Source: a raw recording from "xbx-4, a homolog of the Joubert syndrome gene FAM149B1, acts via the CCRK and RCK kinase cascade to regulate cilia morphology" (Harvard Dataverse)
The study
The authors study XBX-4, the worm homolog of the Joubert syndrome protein FAM149B1, in sensory cilia. They film GFP-tagged XBX-4 in live wild-type and dyf-18 mutant worms (DYF-18 is the worm's CCRK kinase), in AWA, amphid and phasmid neurons, to make kymographs and measure particle velocities.

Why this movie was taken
It is one of many recordings for that comparison, here a dyf-18 mutant head imaged at the cilia of the AWA olfactory neuron. All recordings were deposited, including ones filed as not moving or discarded, so movement should not be assumed. Grey is XBX-4::GFP from a gpa-4-derived AWA promoter (promoter and tag order inferred from the file name); dendrites and tissue autofluorescence may also appear. Single plane, one channel (488 nm), 324 frames 0.301 s apart, 0 to 97.1 s; 512 x 512 px, 0.133 µm per pixel. No stimulus recorded; age, immobilisation and orientation unknown. Light smoothing, fixed contrast, gamma 0.5 (brightest spots may clip), no bleach correction. Probably motion-aligned by the authors: shifting black edges and whole-image jumps or rotations can be artefacts.

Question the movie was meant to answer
Where is XBX-4::GFP in AWA cilia of a dyf-18 mutant, and do any particles move along them; if so, in which direction and how fast?

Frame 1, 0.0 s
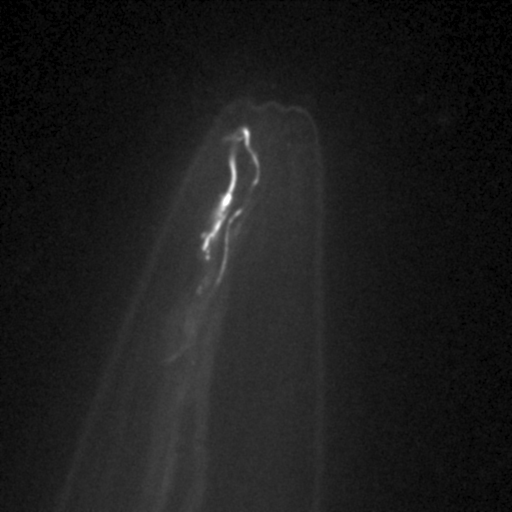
The AWA olfactory neurons, one on each side of the head, send a dendrite to the nose, where a cilium carries receptors for volatile odours. In wild type, this cilium branches into a bushy arbor within the amphid sheath glial cell. Kinesin-2 carries intraflagellar transport (IFT) trains tipward along its microtubules, and dynein returns them. In earlier work, loss of DYF-18/CCRK, which acts with the MAK kinase DYF-5, left AWA cilia overlong and poorly branched, with altered microtubules and IFT motor distribution. This recording asks whether XBX-4::GFP still enters such cilia and whether it travels like IFT cargo or stays put.

Here XBX-4::GFP fills a few long, largely unbranched processes behind the lips, consistent with the mutant shape. The brightest has a smooth shaft leading toward the nose from a dense swelling, probably near the ciliary base, and a clumpy, beaded stretch behind it, where protein may accumulate in the distal dendrite. A thinner process runs backward from a bright bend near the nose and fades partway, probably leaving the focal plane. It could be an overgrown cilium folding back or part of the other AWA, so base and tip remain uncertain. A single frame cannot show transport.

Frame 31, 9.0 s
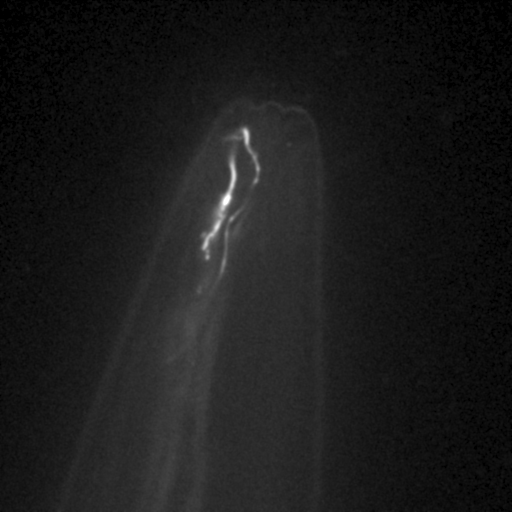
XBX-4::GFP travels along the AWA processes from the start, as bright spots passing over a steadier pool. In the thin process, spots move away from the nose along its nose-side part at about 0.6 µm/s and speed up along the rear segment, from about 0.9 to 1.4 µm/s. One enters the rear segment in the first second and reaches its far end by 9 s, about 11 µm on. The beading of the nose-side part by 9 s is therefore a row of such spots, and the hooked start of the rear segment dims and recovers as successive ones pass.

In the bright shaft, fainter spots move the other way in space, from the swelling toward the nose, at about 0.6 to 0.7 µm/s. Movement out of the swelling in the shaft and away from the nose in the thin process would be a single direction if this is one cilium folded back from the nose. The swelling would then be its base and these runs anterograde IFT, probably driven by kinesin-2.

The swelling and the clumps behind it keep their shape, so protein there is either bound or exchanging without net change.

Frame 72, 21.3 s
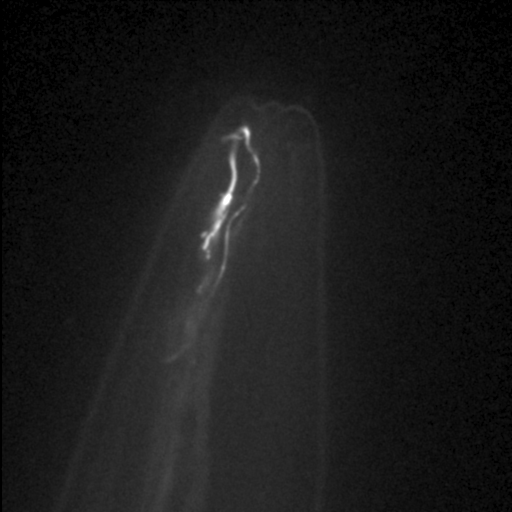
XBX-4::GFP keeps streaming along the AWA processes, and trains now cross the dim bridge of the thin process. One that passed the bend near the nose at about 2 s comes through the bridge between roughly 13 and 17 s and continues along the rear segment, gaining speed from 0.6 to about 1.3 µm/s. The two segments are therefore parts of one fibre carrying one stream of traffic, and the bridge is simply out of focus. Dimming of the bead at the end of the nose-side part and sharpening of the nearest rear segment fit successive trains passing.

A rarer, faster run goes the other way. From about 19 s a faint spot travels from the far end of the rear segment toward the nose at 2.5 to 3 µm/s. This is probably retrograde, dynein-driven transport.

Around 15 to 16 s the swelling and the nose end of the shaft brighten within about 2 s while the nose-side thin process dims. That part is a change of focus, and it lets the shaft be seen reaching the crosspiece beside the bend. The swelling and the side-knobbed clumps show no directed movement.

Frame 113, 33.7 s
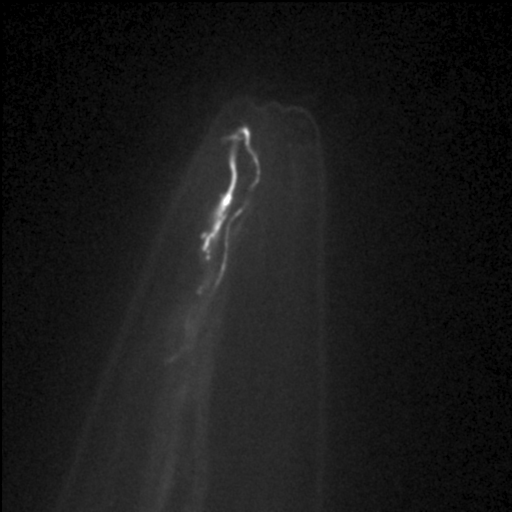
The AWA cilium continues to move XBX-4::GFP steadily. A spot leaves the swelling at about 23 s and travels nearly 6 µm up the shaft toward the nose by 33 s, at about 0.6 µm/s. In the thin process, spots leave the bend region at a similar pace and run faster beyond the bridge, reaching about 1.3 µm/s. One gains the far part of the rear segment by 33 s. The bead at the nose-side end of that segment at 33.7 s is one of this series passing through.

These speeds resemble anterograde IFT in other C. elegans cilia, where trains run at 0.7 to 0.8 µm/s in the middle segment and about 1.2 to 1.3 µm/s distally [PMC3112216]. There the change reflects slow kinesin-II giving way to OSM-3 alone. A similar handover could explain the acceleration here, but no motor is labelled, and a fibre sloping in depth would look slower than it is. The fast run toward the nose that began near 19 s ends near the front of the rear segment at about 23 s.

The clumps, side knobs and tiny end dots stay put, so they hold XBX-4 outside this traffic, perhaps in fine membrane extensions or deposits. The slight dimming of the swelling need not mean loss of protein, since focus drifts and the label bleaches.

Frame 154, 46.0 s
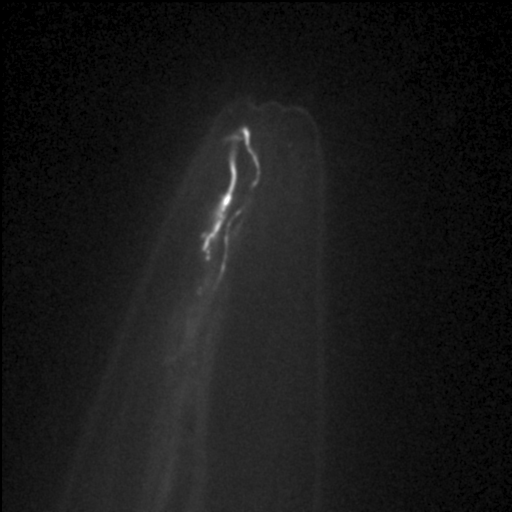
The AWA cilium sends XBX-4::GFP trains down the thin process about one every 3 s in this interval. A spot at the nose-side end of the rear segment at 33.4 s moves backward along it over the next seconds, and others follow behind. One train that left the bend region at about 20 s travels the length of the rear segment, at 1.3 µm/s by the end, and approaches its far limit by 44 s. The patchy look of the thin process is this traffic, and the bead marking the rear end of the nose-side part at 46 s sits where successive trains pass out of focus toward the bridge.

In the shaft, spots still move from the swelling toward the nose at about 0.5 to 0.6 µm/s. Regular departures suggest that XBX-4 is loaded repeatedly at the swelling, as expected of cargo or a passenger on IFT trains.

The slow dimming of the swelling, of the rear curved fibre and of the link between shaft and crosspiece is a gradual drift of focus with some bleaching. The clumps and end dots behind the swelling hold their positions and show no directed movement.

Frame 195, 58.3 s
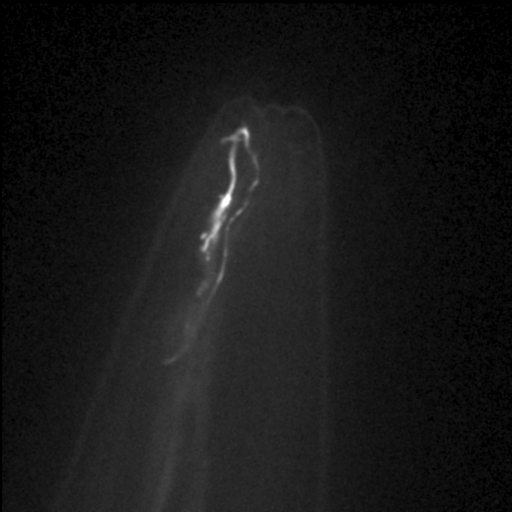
The AWA cilium goes on transporting XBX-4::GFP through two abrupt focus changes, at about 50 s and, larger, at about 53 s. At the second, within about a second, the rear curved fibre and the bridge sharpen, the shaft meets the crosspiece and the nose-side thin process and end dots blur. Such simultaneous changes are optical, but the tracks of moving spots run straight through them.

With the bridge clearer, the short segments spanning it can be seen to be trains. One crosses it from about 53 s and accelerates down the rear segment, from roughly 0.65 µm/s at the bridge, while another follows close behind. The thin process is therefore one continuous fibre. If it joins the curved fibre it would be about 35 µm long, though the curved part shows no movement that can be followed.

In the shaft, a bright spot leaves the swelling at about 51 s and climbs toward the nose at 0.5 µm/s. Repeated departures from this end support the swelling as the ciliary base. The swelling's return to its earlier brightness follows the refocusing.

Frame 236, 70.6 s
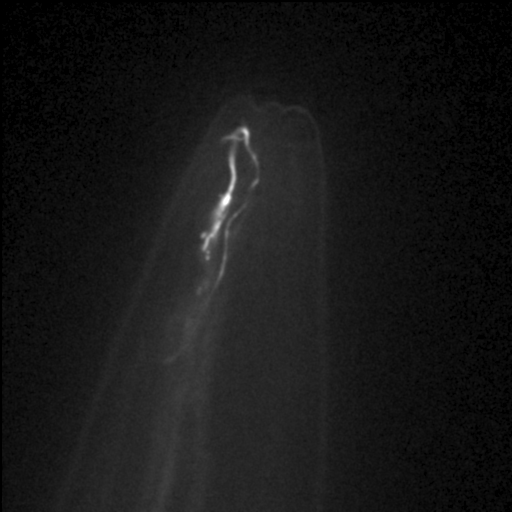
A train of XBX-4::GFP now links the two halves of the AWA cilium. It climbs the shaft at about 0.5 µm/s, reaches the crosspiece near 64 s, rounds the bend by about 69 s and enters the thin process at 0.6 to 0.7 µm/s. This makes it likely that the shaft and thin process are one cilium that runs forward to the nose and folds back, although bright overlapping strands at the bend leave some doubt. The swelling would be its base and the rear of the thin process its distal part.

Farther back, the train that crossed the bridge at about 53 s reaches the limit of the visible rear segment by 70 s. Another crosses from about 60 s and speeds up to about 1.3 µm/s. The bridge changes from a chain of segments to a fainter, smoother line as trains move on and focus drifts.

The end dots sharpen again at the same sites, so they are stationary structures that had left focus. Near the nose, two strands enclose a small gap beside the crosspiece, which also has a short free arm, possibly a remnant of the branching seen in wild type. Some trains may enter this arm too, but its small size leaves that uncertain.

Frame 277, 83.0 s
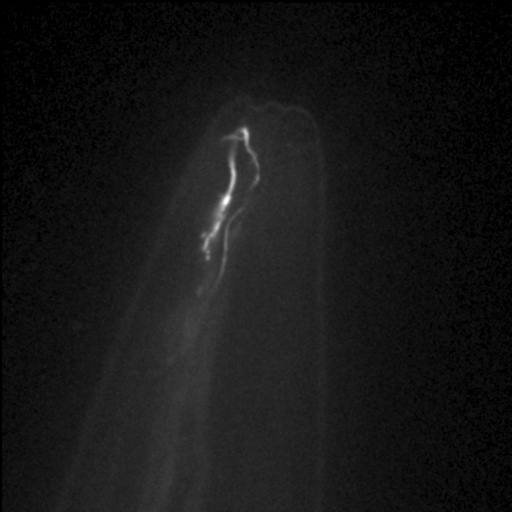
The AWA cilium now shows XBX-4::GFP travelling in both directions. Most trains still run away from the nose along the thin process, including the one that rounded the bend at about 69 s, which crosses the bridge near 80 s at 0.6 to 0.7 µm/s. Two faint spots run the other way along the rear segment, at about 77 s and 82 s, each at roughly 2.5 to 3 µm/s. These are probably retrograde runs, brief and rare beside the steady outward traffic, and faster than the 1.1 to 1.35 µm/s of dynein-driven IFT reported in other C. elegans cilia [PMC3112216].

The brightening at the nose-side end of the rear segment at 77 to 79 s combines such a run arriving there with an outward train setting off along it. The bead on the near side of the bridge fades as trains pass on, while loss of focus also weakens the bridge.

In the shaft, spots keep leaving the swelling toward the nose at about 0.5 µm/s. The swelling, bend and curved fibre dim together and slowly, which fits drifting focus and bleaching better than protein leaving. Clumps and end dots stay in place.

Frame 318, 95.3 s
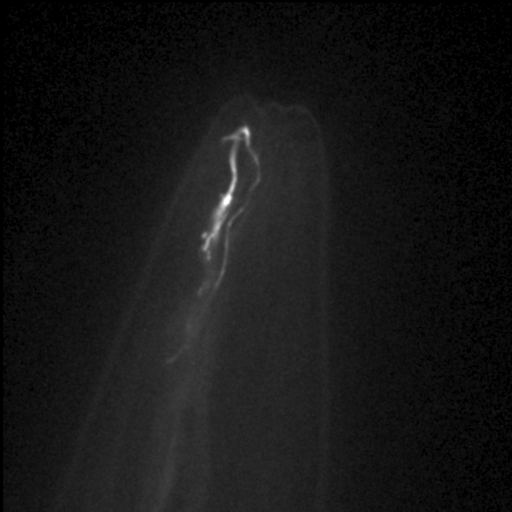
The AWA cilium continues to transport XBX-4::GFP as before. The train that rounded the nose at about 69 s speeds up along the rear segment to about 1.4 µm/s and nears its visible end at 93 s. If it is the same train that left the swelling at about 51 s, it has covered some 33 µm in about 41 s. Others follow it through the bridge, one leaving the front of the rear segment at about 88 s at roughly 1.4 µm/s. The brightenings along the rear segment are these runs.

At about 93 s another abrupt focus change, complete in under a second, brightens the swelling and the nose end of the shaft and brings back the curved fibre, while the nose-side thin process and the end dots dim. The return of the swelling's brightness shows that most of its earlier loss was optical.

The refocused bridge lets the thin process be traced almost unbroken from the bend through its rear segment, with trains visible inside it. The clumps keep their pattern without directed movement, in contrast to the busy cilium in front of them. Without wild type alongside, neither the speeds nor the static clumps can be attributed to losing DYF-18.

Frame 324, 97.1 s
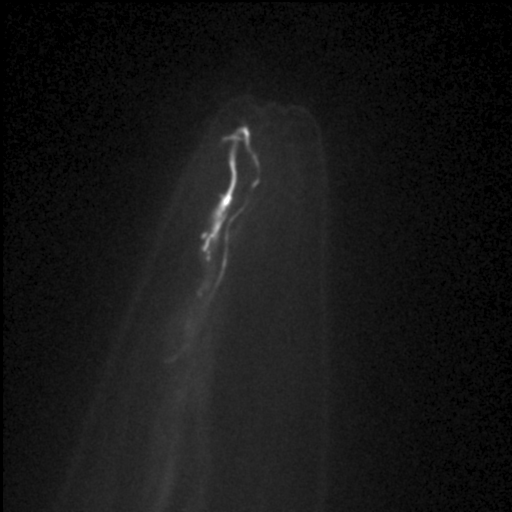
The AWA cilium is still moving XBX-4::GFP in its last 2 s. A spot midway along the rear segment advances backward from frame to frame at about 1.3 µm/s, and another clears the bridge at about 96 s. As that one leaves, a bead sharpens at the rear end of the nose-side part, where earlier trains passed toward the bridge. It is probably the next train, though half a second is too short to follow it. The swelling, clumps and end dots keep their places.

Over 97 s, this dyf-18 mutant carries XBX-4::GFP outward from the swelling toward the nose at 0.5 to 0.7 µm/s, then back along the thin process, rising from 0.6 to about 1.3 µm/s, with a few faster runs in the opposite direction. XBX-4 therefore enters the overlong cilium and travels like IFT cargo despite the loss of DYF-18, alongside a stationary pool behind the swelling. Labelling a kinesin or an IFT protein together with XBX-4 would test whether it rides IFT trains.

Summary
AWA sends a dendrite to the nose, where its cilium detects volatile odours. In earlier work, IFT motors built and supplied this cilium, and loss of DYF-18 left it overlong and poorly branched.

In this mutant, XBX-4::GFP fills long, sparsely branched processes and moves along them throughout, from 0 to 97.1 s. Spots leave a dense swelling, climb a smooth shaft to the nose, and run back along a thin process for about 25 µm. They cross its dim bridge and accelerate on the way. At least three fainter, faster runs go the other way. The swelling is therefore probably the ciliary base and the rear of the thin process the distal cilium, folded back from the nose. The clumps, side knobs and end dots behind the swelling show no directed movement.

Focus drifts slowly and changes abruptly at about 15 to 16, 50, 53 and 93 s, which alters brightness in many places together. The tracks of moving spots continue through these changes.

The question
The movie answers the question. XBX-4::GFP lies in the swelling, the clumps behind it and along the cilium, and particles move in the cilium. Outward runs go at 0.5 to 0.7 µm/s in the shaft, 0.55 to 0.7 µm/s in the nose-side thin process, and 0.75 to 1.1 µm/s rising to 1.1 to 1.45 µm/s in the rear segment. About one train every 3 s passes there. Opposite runs at about 21, 77 and 82 s go at roughly 2.5 to 3 µm/s. All are in-plane speeds, so a fibre sloping in depth moves faster than stated.

Outward and retrograde are inferred from the swelling as source and from the speed pattern, which resembles other C. elegans cilia, where trains run at about 0.75 and then 1.2 to 1.3 µm/s [PMC3112216]. There is no base or tip marker. Another dyf-18 recording of the set also shows repeated outward runs from its bright base. A wild-type one shows a few faint runs, with too little cilium in focus to compare speeds, so an effect of losing DYF-18 can't be judged from these.

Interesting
1. Trains roughly double their speed along the thin process, from about 0.6 µm/s near the nose to 1.3 µm/s at its rear (throughout; clear at 33 to 46 s). Slow kinesin-II may give way to OSM-3, as in amphid channel cilia, but the fibre's slope in depth could contribute. Confidence in the acceleration is high, in the cause low. Tagged motors and a z-stack would separate these.

2. One train can be followed from the shaft round the bend into the thin process (about 59 to 69 s), and on to its rear by 93 s. This points to a single folded cilium at least 34 µm long, or about 45 µm if the curved fibre belongs to it. Confidence is moderate, because strands overlap at the bend. A transition-zone marker and labelling of one AWA only would settle it.

3. The clumps, knobs and end dots behind the swelling hold XBX-4::GFP but carry no visible traffic, and the dots blur by 58.3 s and return at the same sites by 70.6 s. They could be distal dendrite, stable deposits, or branches of the periciliary membrane like those AWA forms when IFT fails [PMC11593760], although IFT is running here. Confidence is low. A membrane marker would show branches, and photobleaching single dots would show whether their XBX-4 exchanges.

